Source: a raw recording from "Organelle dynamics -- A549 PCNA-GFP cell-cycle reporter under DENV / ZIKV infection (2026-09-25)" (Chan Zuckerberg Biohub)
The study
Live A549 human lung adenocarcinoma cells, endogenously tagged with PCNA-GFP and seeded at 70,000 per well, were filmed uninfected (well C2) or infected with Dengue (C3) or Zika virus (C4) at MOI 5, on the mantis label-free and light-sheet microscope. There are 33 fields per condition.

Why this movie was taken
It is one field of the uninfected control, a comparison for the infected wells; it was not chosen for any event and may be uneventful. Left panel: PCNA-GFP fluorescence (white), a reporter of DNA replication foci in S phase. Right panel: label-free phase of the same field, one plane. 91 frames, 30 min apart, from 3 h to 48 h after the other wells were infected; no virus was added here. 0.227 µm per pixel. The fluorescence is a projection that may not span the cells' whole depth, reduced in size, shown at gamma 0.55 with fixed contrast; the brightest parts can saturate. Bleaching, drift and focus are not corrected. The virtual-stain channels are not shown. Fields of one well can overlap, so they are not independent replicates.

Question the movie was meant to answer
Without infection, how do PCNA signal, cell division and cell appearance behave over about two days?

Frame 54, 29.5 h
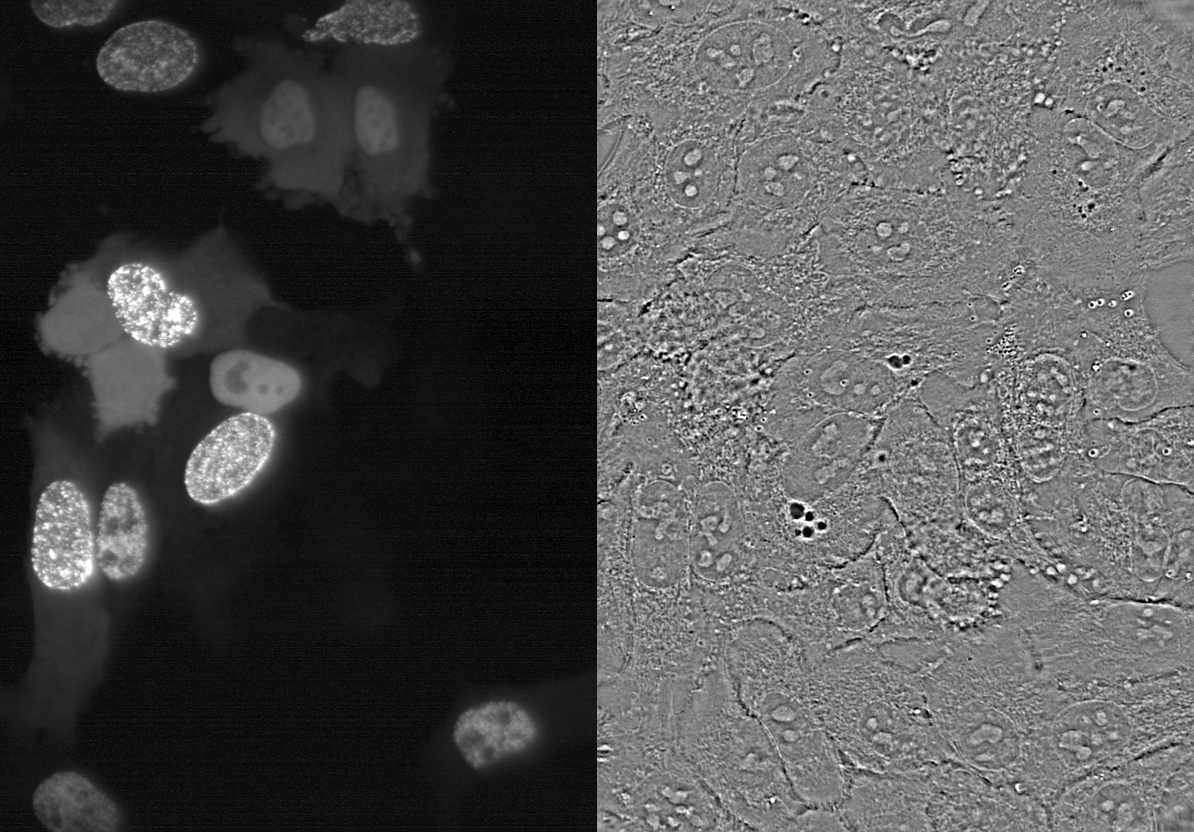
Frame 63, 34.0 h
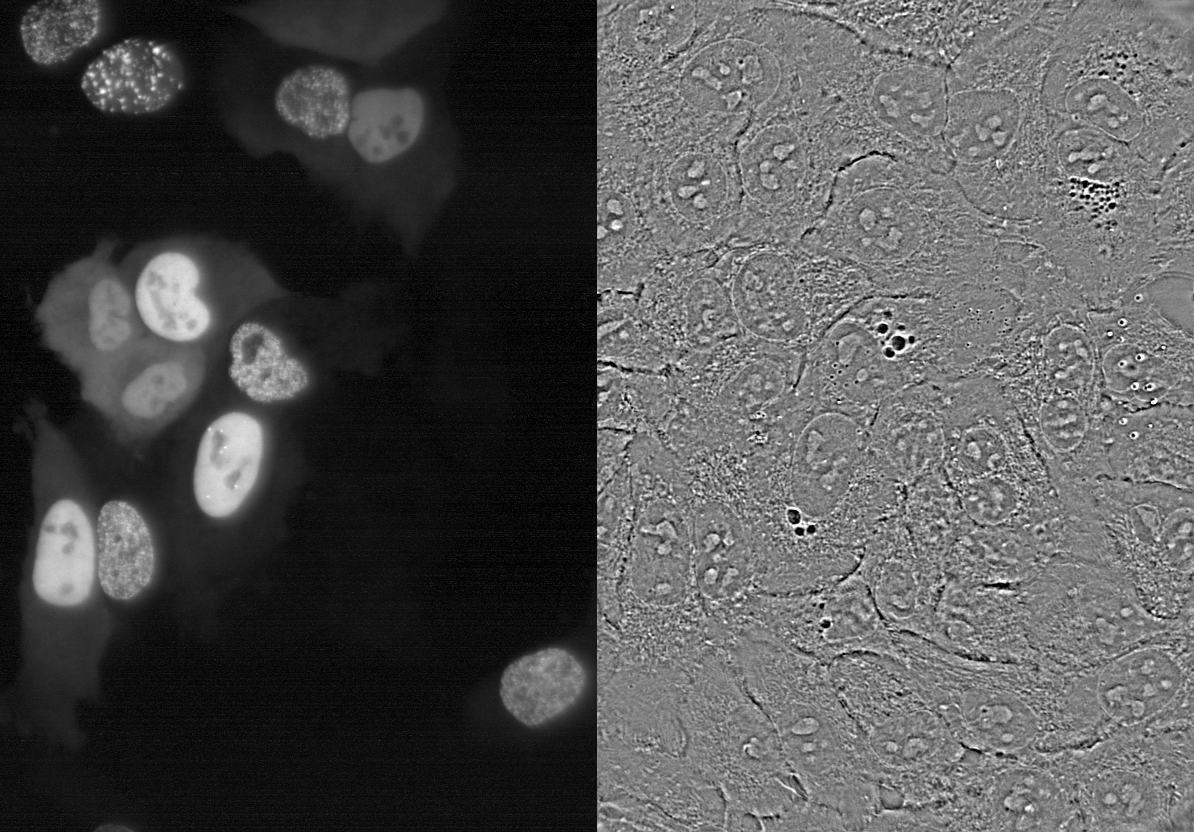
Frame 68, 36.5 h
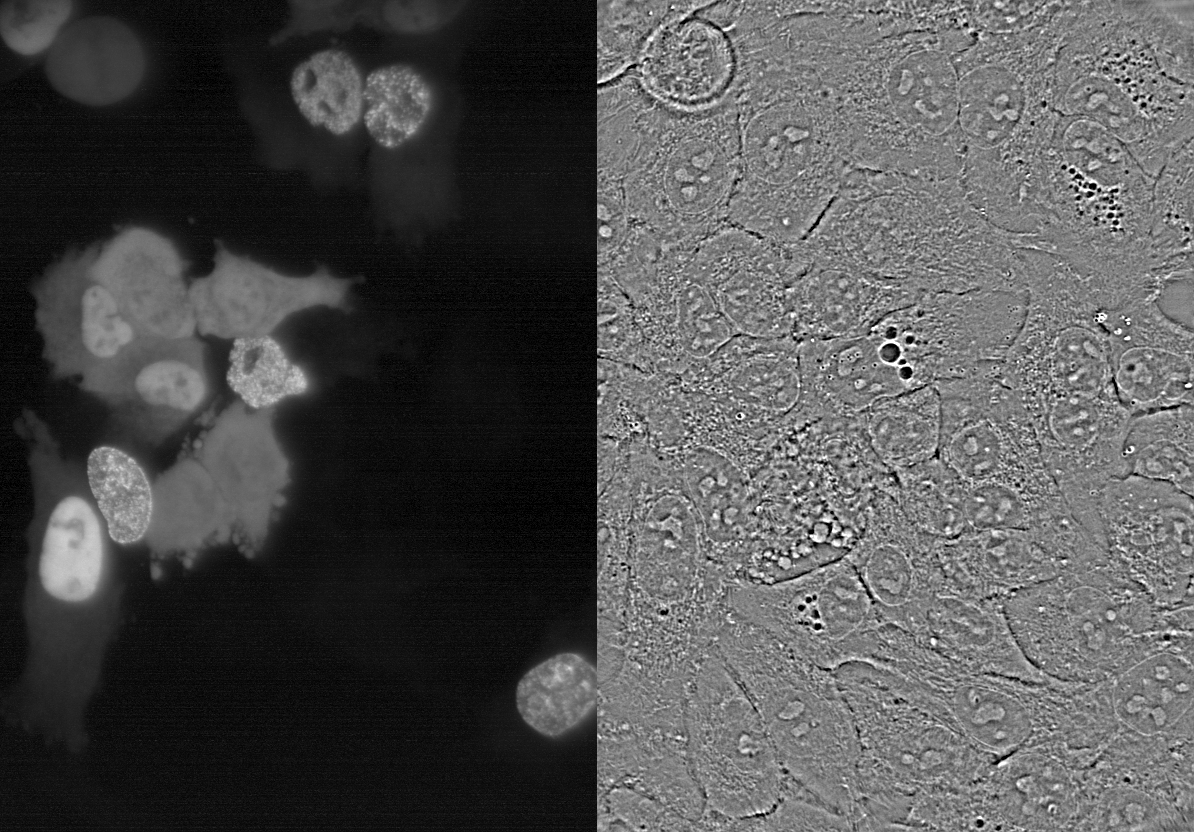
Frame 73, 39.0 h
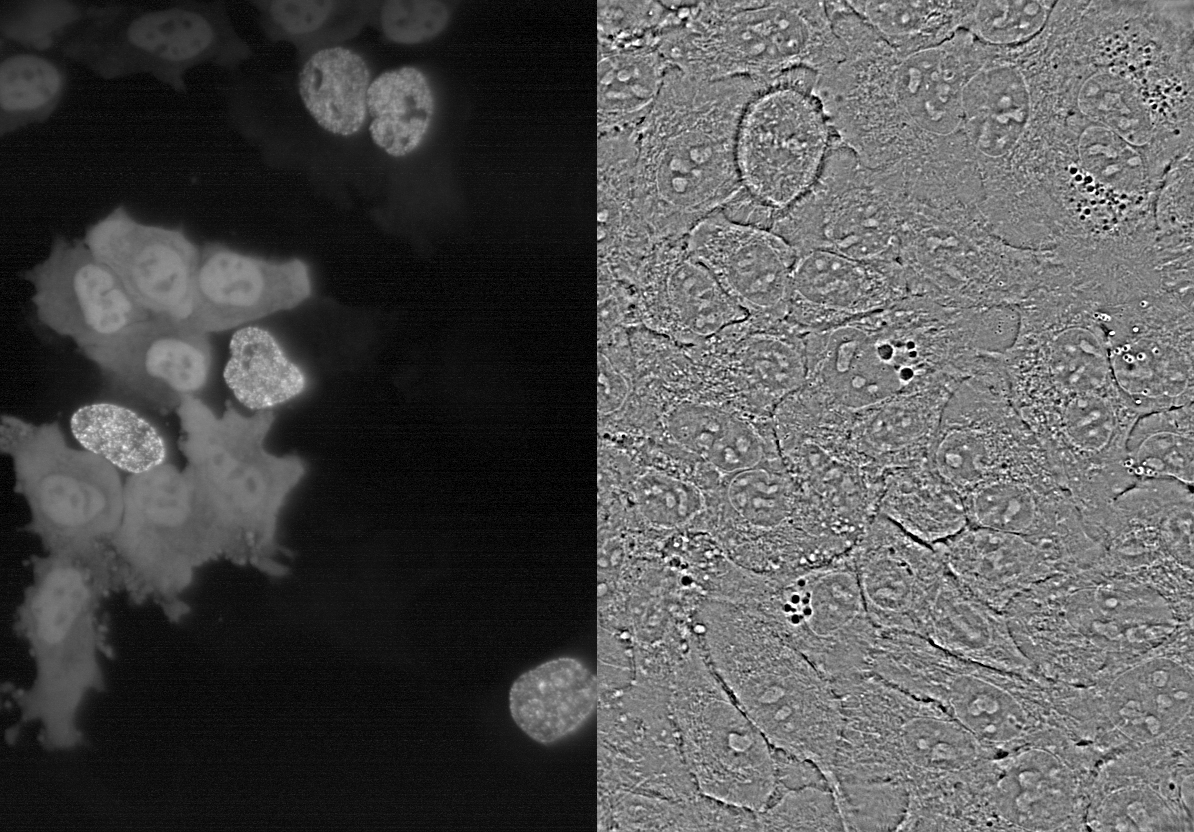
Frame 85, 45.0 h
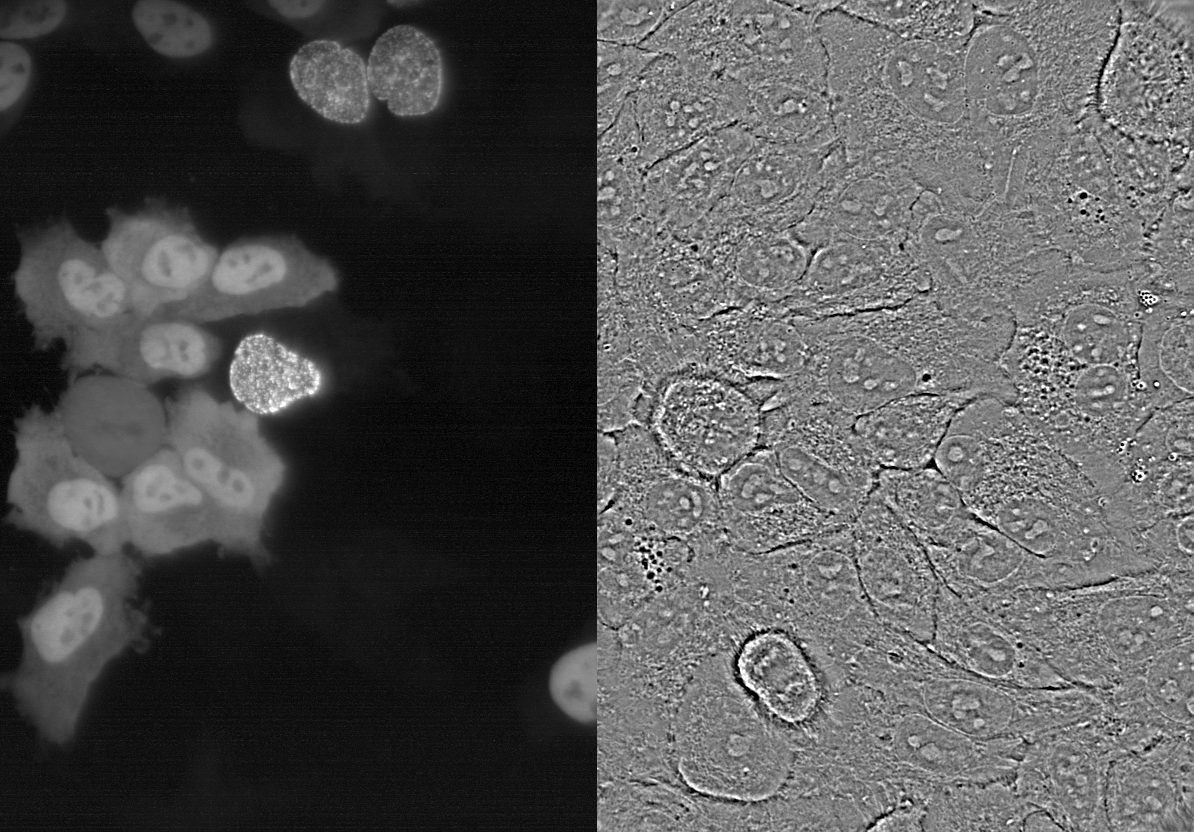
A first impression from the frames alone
Cytoplasmic PCNA persists for 10-18 h in all eight late daughters, and none of them enters S phase. Seen: after four separate divisions PCNA-GFP re-enters the nucleus slowly, and all eight daughters still have obvious cytoplasmic signal at 48.0 h. All eight nuclei are still smooth, 10 to 18.5 h after birth. Daughters elsewhere that cleared the cytoplasm sooner entered S after about 5-7.5 h (pairs from 21.5 and 29.0 h). Counter-evidence: the pair already born at 3.0 h re-imported PCNA quickly yet waited about 15 and 28 h, so fast import does not ensure a short G1. Inference: slow import or cytoplasmic retention may mark, or share a cause with, a long G1. Candidates are weak nuclear transport after mitosis, PCNA beyond what the nucleus imports or retains, or an early quiescence-like state. The notes report slow import and long G1 separately; their co-occurrence in all eight cells is the new point. Only the 29.5 h pair has waited unusually long, the others may simply be young, and lineages are not independent.

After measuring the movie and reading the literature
Late-born cells keep cytoplasmic PCNA, delay DNA copying
In one uninfected field, eight of eight late-born lung cancer cells kept a DNA-replication protein partly outside the nucleus and had not begun copying DNA when filming ended 10 to 18.5 hours after their birth, but in other fields four of eight cells with similarly weak nuclear enrichment began within 10 hours, so it does not by itself predict a long wait.

The tests that the interpretation needs either came out against it or could not be run. Outside this field a low nuclear/cytoplasmic ratio did not predict a late S phase (concordance 0.58, p=0.21, 16 cells, four fields). No 3D data, transport reporter or CDK2/p21 readout exists.

When a cell divides, PCNA spreads through it and must return to the daughters' nuclei. The first reader saw that daughters of four divisions in one patch kept cytoplasmic PCNA and did not start S phase. This is correct for 8 of 8 cells. Three hours after birth their ratio was 1.2-2.6, against 3.35-6.3 in eight other daughters in the field. Nuclear signal matched the early generation; the cytoplasm was two to three times brighter. In well-tracked cells the ratio plateaued and texture stayed flat, by a measure that does jump at S entry elsewhere. Bleaching, focus and saturation do not explain it. The projection could exaggerate cytoplasm in tall, crowded cells, and thus the ratio; it could not hide S foci.

The link to a long G1 is not supported. In this field a high ratio goes with early S entry (0.79), but 6 of the 8 cells were watched for only 10-13 h, and without the eight the ranking falls to 0.40 (10 of 25 comparisons, hand count). Elsewhere 8 cells had ratios below 2.6: four entered S at 4-9.5 h, four waited at least 25.5 h. Across all five fields the ranking is 0.65 (p=0.022 by cell, 0.064 by pair). A main-field cell with ratio 5.2 waited about 28 h.

Persistent cytoplasmic PCNA with smooth nuclei recurs, by eye, in 3 of 4 other control fields, including a pair smooth for 39 h. In other5, two low-ratio cells entered S within 4.5 h, while their daughters, also bright in cytoplasm by eye, stayed smooth about 22 h.

My reading, inferred, is surplus PCNA-GFP in a bright patch plus ordinary G1 cut off by the end of the film. Evidence is mixed: some high-PCNA mothers gave fast-clearing daughters, mitotic totals do not separate the groups, the late fall in S-like nuclei is uneven, and 4 of 4 tracked late-born other4 cells entered S at 7-12.5 h. Pair A and the 22-39 h cells remain unexplained.

The nearest paper opened, PMC5464964, reads quiescence as loss of nuclear PCNA, though not in HeLa. Here nuclear PCNA is kept, so classical quiescence is not shown. What remains new is only the description; my search was limited.

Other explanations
1. Low N/C marks, or shares a cause with, a long G1 (about 15%). For: main field concordance 0.79 (p=0.013, 16 cells); all five fields 0.65 (p=0.022, 32 cells); low cytoplasm ranks early S at 0.92 in the main field. Of 8 low-N/C (<2.6) cells elsewhere, 4 waited at least 25.5 h (one entered at 27 h; one censored at 25.5 h, two at 39 h). Against: the other 4 of 8 entered at 4, 4.5, 8, 9.5 h; other fields 0.58 (p=0.21), cytoplasm 0.56; sister-pair level 0.66, p=0.064; 0.40 in the main field without the eight. A high-N/C cell (5.23) waited 28.5 h. P values ignore lineage and field.

2. Quiescence-like state (about 10%). For: smooth intervals of 22-39 h. Against: nuclear PCNA is kept or rises (A2 0.30 to 0.34, B2 0.26 to 0.41), whereas published quiescence in non-transformed cells loses it; HeLa did not, so A549 may not either. No CDK2, p21 or Rb reporter.

3. Projection and thickness (about 15%): taller crowded cells put cytoplasm above and below the nucleus, raising C and lowering N/C. Cannot remove S foci. Not testable here (no 3D data).

4. S entry itself pulls PCNA into the nucleus (contributes). N rises at onset (0.27 to 0.39; 0.365 to 0.60), but C was often already low before S (o5c 0.104 to 0.027 by 3 h before), so most clearing precedes S. In o2d C stayed near 0.1 through S entry.

5. Slow import specifically (about 5%): no transport reporter; a plateau fits retention or excess better than slow import. Untested.

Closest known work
PMC5464964 (opened in passages), nearest: endogenous mRuby-PCNA. Same: single-cell PCNA tracking, spread to the cytoplasm at mitosis, foci marking S phase, variable G1 length between sisters. Differs: quiescence is read as loss of nuclear PCNA (not in confluent HeLa); passages read do not relate post-mitotic PCNA N/C to G1 length. Left as new: only the description that A549 daughters can keep cytoplasmic PCNA for 10-39 h while smooth.
PMC5364389 (not opened; abstract): spontaneous damage raises p21 and arrests daughters in G1, an ordinary route to long G1.
PMC8703172 (not opened): spontaneous G0 in cancer cells, another reporter.
PMC5069676, PMC3501000, PMC7377826 (not opened): cytoplasmic PCNA in leukaemia cells, neutrophils and osteoclast differentiation.

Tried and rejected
Whole-field segmentation for N/C and seeded outlines: several low-contrast nuclei wrong or merged; discs used for the 3 h ratio. Mitotic totals: do not separate the groups and depend on focus and rounding. Bleaching: field signal rises (13.0 to 27.3 thousand units, main). Focus loss: neighbours show sharp foci in the same frames. Saturation: late-cell levels well below 255. Not run: N/C of the other5 granddaughters (by eye only), local density, lineage-aware survival model, repeat disc placement, the infected wells. Not possible: true 3D ratios, transport, CDK2 or p21 readout.

